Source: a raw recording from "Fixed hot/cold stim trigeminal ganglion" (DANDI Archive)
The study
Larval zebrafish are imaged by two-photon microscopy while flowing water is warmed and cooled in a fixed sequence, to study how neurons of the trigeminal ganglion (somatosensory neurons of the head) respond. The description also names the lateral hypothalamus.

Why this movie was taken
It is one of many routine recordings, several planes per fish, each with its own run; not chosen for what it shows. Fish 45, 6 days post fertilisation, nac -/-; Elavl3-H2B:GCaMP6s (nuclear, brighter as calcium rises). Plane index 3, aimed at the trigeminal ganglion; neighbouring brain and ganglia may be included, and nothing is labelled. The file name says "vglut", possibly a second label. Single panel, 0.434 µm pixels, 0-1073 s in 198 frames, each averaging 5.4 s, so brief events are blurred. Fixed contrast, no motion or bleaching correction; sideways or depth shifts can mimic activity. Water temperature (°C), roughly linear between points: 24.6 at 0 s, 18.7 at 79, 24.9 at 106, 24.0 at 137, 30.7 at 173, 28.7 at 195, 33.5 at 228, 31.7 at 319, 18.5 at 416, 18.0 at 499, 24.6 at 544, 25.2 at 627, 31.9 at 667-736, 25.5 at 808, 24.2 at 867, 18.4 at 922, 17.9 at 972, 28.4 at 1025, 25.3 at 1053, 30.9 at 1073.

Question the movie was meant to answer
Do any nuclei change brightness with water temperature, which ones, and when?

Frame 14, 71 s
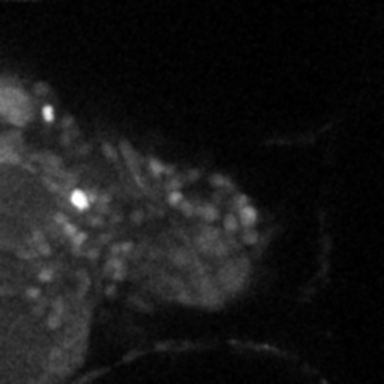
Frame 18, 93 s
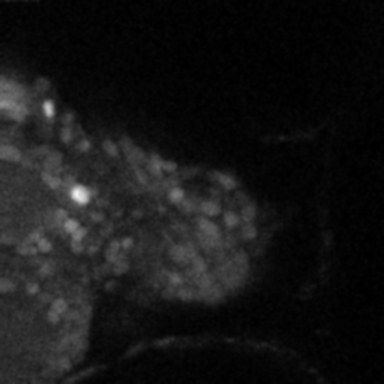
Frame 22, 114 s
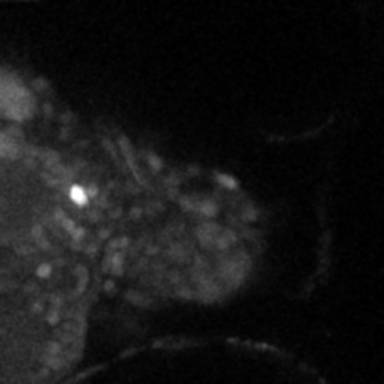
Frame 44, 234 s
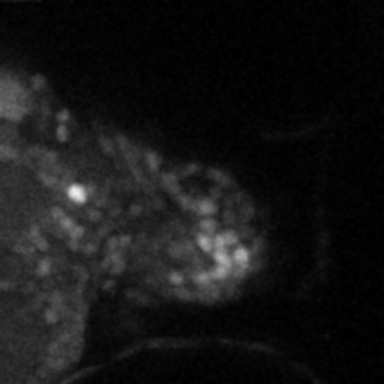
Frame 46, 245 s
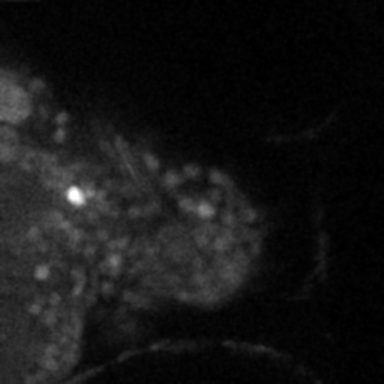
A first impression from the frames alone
Rim cold cells may shift their onset temperature with recent history while a neighbouring cell keeps an absolute one. Outer-rim nuclei brighten near 20 °C when cooling starts from about 24.6 °C (60-71 s). From about 32 °C they brighten at 24-23 °C (376-381 s) and near 25.7 °C (806 s). From 24.2 °C they are brightest only near 18.3 °C (931-948 s). That is a drop of roughly 5-8 °C below the adapted temperature each time. The compact nucleus is strong only near 20-21 °C and below, and fades at 19-21 °C on both rewarmings, apart from brief bursts near 22.5-23 °C. Relative and absolute cold encoders side by side would give the brain both change and level. Adapting cold receptors are known elsewhere; finding both types in one larval cluster is the inference here.

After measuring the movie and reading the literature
Neighbouring cold cells answer to different cooling histories
What looked like one group of edge cells in a larval zebrafish sensory cluster changing its cold threshold is at least three neighbouring cells taking turns, and although some cold-responsive cells switch on at warmer temperatures when cooling starts from warmer water, no neighbour could be shown to report absolute temperature.

The test that would decide this, equal-rate cooling from several holding temperatures, was not part of the stimulus, and each ramp was given once. What follows is narrower than the original claim.

The rim signal is not one set of cells. It resolves into at least three touching nuclei that take turns. B bursts at 23-26 °C when cooling begins from 32 °C, then fades while the water keeps cooling, and returns at 18.3 °C on the last ramp. C is strongest on the last ramp and nearly silent at 18 °C reached from 32 °C. A joins three ramps. The reader's four onset temperatures therefore combine different nuclei, one of its own refuting conditions, and a constant 5-8 °C drop fails. One of the three, B, does fit a history-dependent onset.

Neither of the two nuclei matching the compact cell is an absolute encoder: both are much brighter at 21-23 °C while cooling than while rewarming (153 v 15, 82 v 6), and both fade during steady 18 °C. Change-sensitive models fit better, though held-out fits separate them only slightly. A different nucleus, I, is absolute-like.

Across three fish, cold cells tend to start warmer when cooling from 32 °C: 17 of 19 cells against the late ramp from 24 °C, 15 of 17 against the first. Those are the few that crossed threshold on both ramps, out of 109. Removing the 24 °C ceiling leaves 16 v 2 (median 2.0 °C). At matched temperature, 66 of 109 are brighter after 32 °C and 26 dimmer. Counting only lateral-cluster nuclei gives 8 of 9 and 28 v 12 of 45; one fish 48 plane reverses when the selection filter is also dropped. The long ramp is about 1.5 times faster, so starting temperature and rate remain tangled. The two ramps from 24 °C agree under default settings but differ under another, which weakens the control.

Could processing have produced it? Single-plane imaging projects nothing, but neighbouring nuclei blur together, which created the apparent single rim. The 5.4 s averaging can shift an onset by under 1 °C and would hide brief bursts. Display clipping affects G, not B or C at their peaks in a way that reverses them. Depth change is made less likely, not excluded: frames with texture as alike as adjacent frames still show C at 187 v 2.

The nearest paper opened describes mammalian cold endings with dynamic, static and adapting components, and a review describes a moving set point in mice. The record reports no responses, and no source paper was found. The likely reading is a familiar dynamic cold response in a larval fish, with cell mixing producing the rim shift. Cause and molecule are untested.

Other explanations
1. Rim cells adapt while a compact neighbour is absolute (first reader). Tests: same-nucleus onset (B fits; A is inconsistent between R1 and R3b, 20.1 v 22.6 °C from the same 24 °C; C does the reverse) and hysteresis of the compact nucleus (0 of 2 absolute). About 8% as stated. I is absolute-like but is not the compact nucleus named.

2. Cooling rate. R2 is -0.14 to -0.16 °C/s, the others about -0.09 to -0.11. For: R2 recruits most cells (70 of 109 cross threshold; 25, 22 and 35 on R1, R3a, R3b). Against: R3a has R3b's rate but cells shared by both start warmer, 5 of 5 (27 of 27 without the filter; capped at 24 °C, 13 warmer, 0 colder, the rest tied). R3b cannot show onsets above 24 °C, so most of that gap is forced by design. Rate likely contributes; about 35% as a substantial part.

3. Depth change. For: texture changes in the cold; A, B and E dip together near 392-398 s. Against: texture-matched frames still differ (C 187 v 2; B 195 v 0); effect seen in other fish. About 12% as main cause; texture matching is indirect, so a few micrometres cannot be excluded.

4. Single-trial variability or order effects. For: the nucleus at G's position is strong on R3b in another run of this fish (222) but weak here; R3b v R1 is unstable. Not excluded, about 25% as main cause of the cell-by-cell differences.

5. Water probe ahead of tissue, or indicator delay: would make the faster R2 look colder, opposite to what is seen.

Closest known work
NEAREST OPENED: PMC4591370 (opened), model compared with mouse corneal recordings: cold endings fire transiently on cooling, fall silent on rewarming and adapt by TRPM8 desensitisation while keeping a static response. Same: dynamic plus static cold coding, hysteresis, dependence on rate and adaptation. Differs: mammal, spikes, faster ramps. What is left as new is only the animal and the side-by-side view of several nuclei with different ramp preferences.

PMC7153793 (opened): review stating that mouse paw withdrawal follows the difference from adapted temperature rather than absolute temperature, through PLC/TRPM8; cites Brenner 2014 (PMC4197096, tried, unavailable). Same: moving set point. Differs: mouse behaviour.

PMC5492152 (opened): mouse fibres with mainly static or mainly dynamic cold responses and different thresholds. Same: mixed types. Differs: single fibres; no shift with holding temperature in the passages read.

PMC7468449 (opened): review of cold channels and thresholds; no zebrafish test in the passages read. Cites Madrid 2009 on variable trigeminal thresholds (PMC6666436, tried, unavailable).

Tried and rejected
- Whole-rim traces: A, B and C overlap; demixed instead.
- First registration failed on an argument error; redone.
- Fixed drop below the adapted temperature: rejected.
- Compact nucleus as absolute encoder: G and H both rejected.
- Leave-one-ramp-out models: negative held-out R2 for B and C under every model, and for E except 0.20 for the mixed model; no model claim for these.
- Fish 45 z1 R1: excluded, plane jump near 275 s.
- Fish 48 z4: 10 weak cold ROIs, no pairs.
- Quiet at 25 °C as proof against an absolute threshold: 19 of 22 weakened to 30 of 63 when the selection filter was removed, so dropped.
- R3b v R1 as a clean null: dropped, unstable across settings.
- ROI sets include brain nuclei; repeated with lateral-cluster nuclei only. Trigeminal identity is not established.

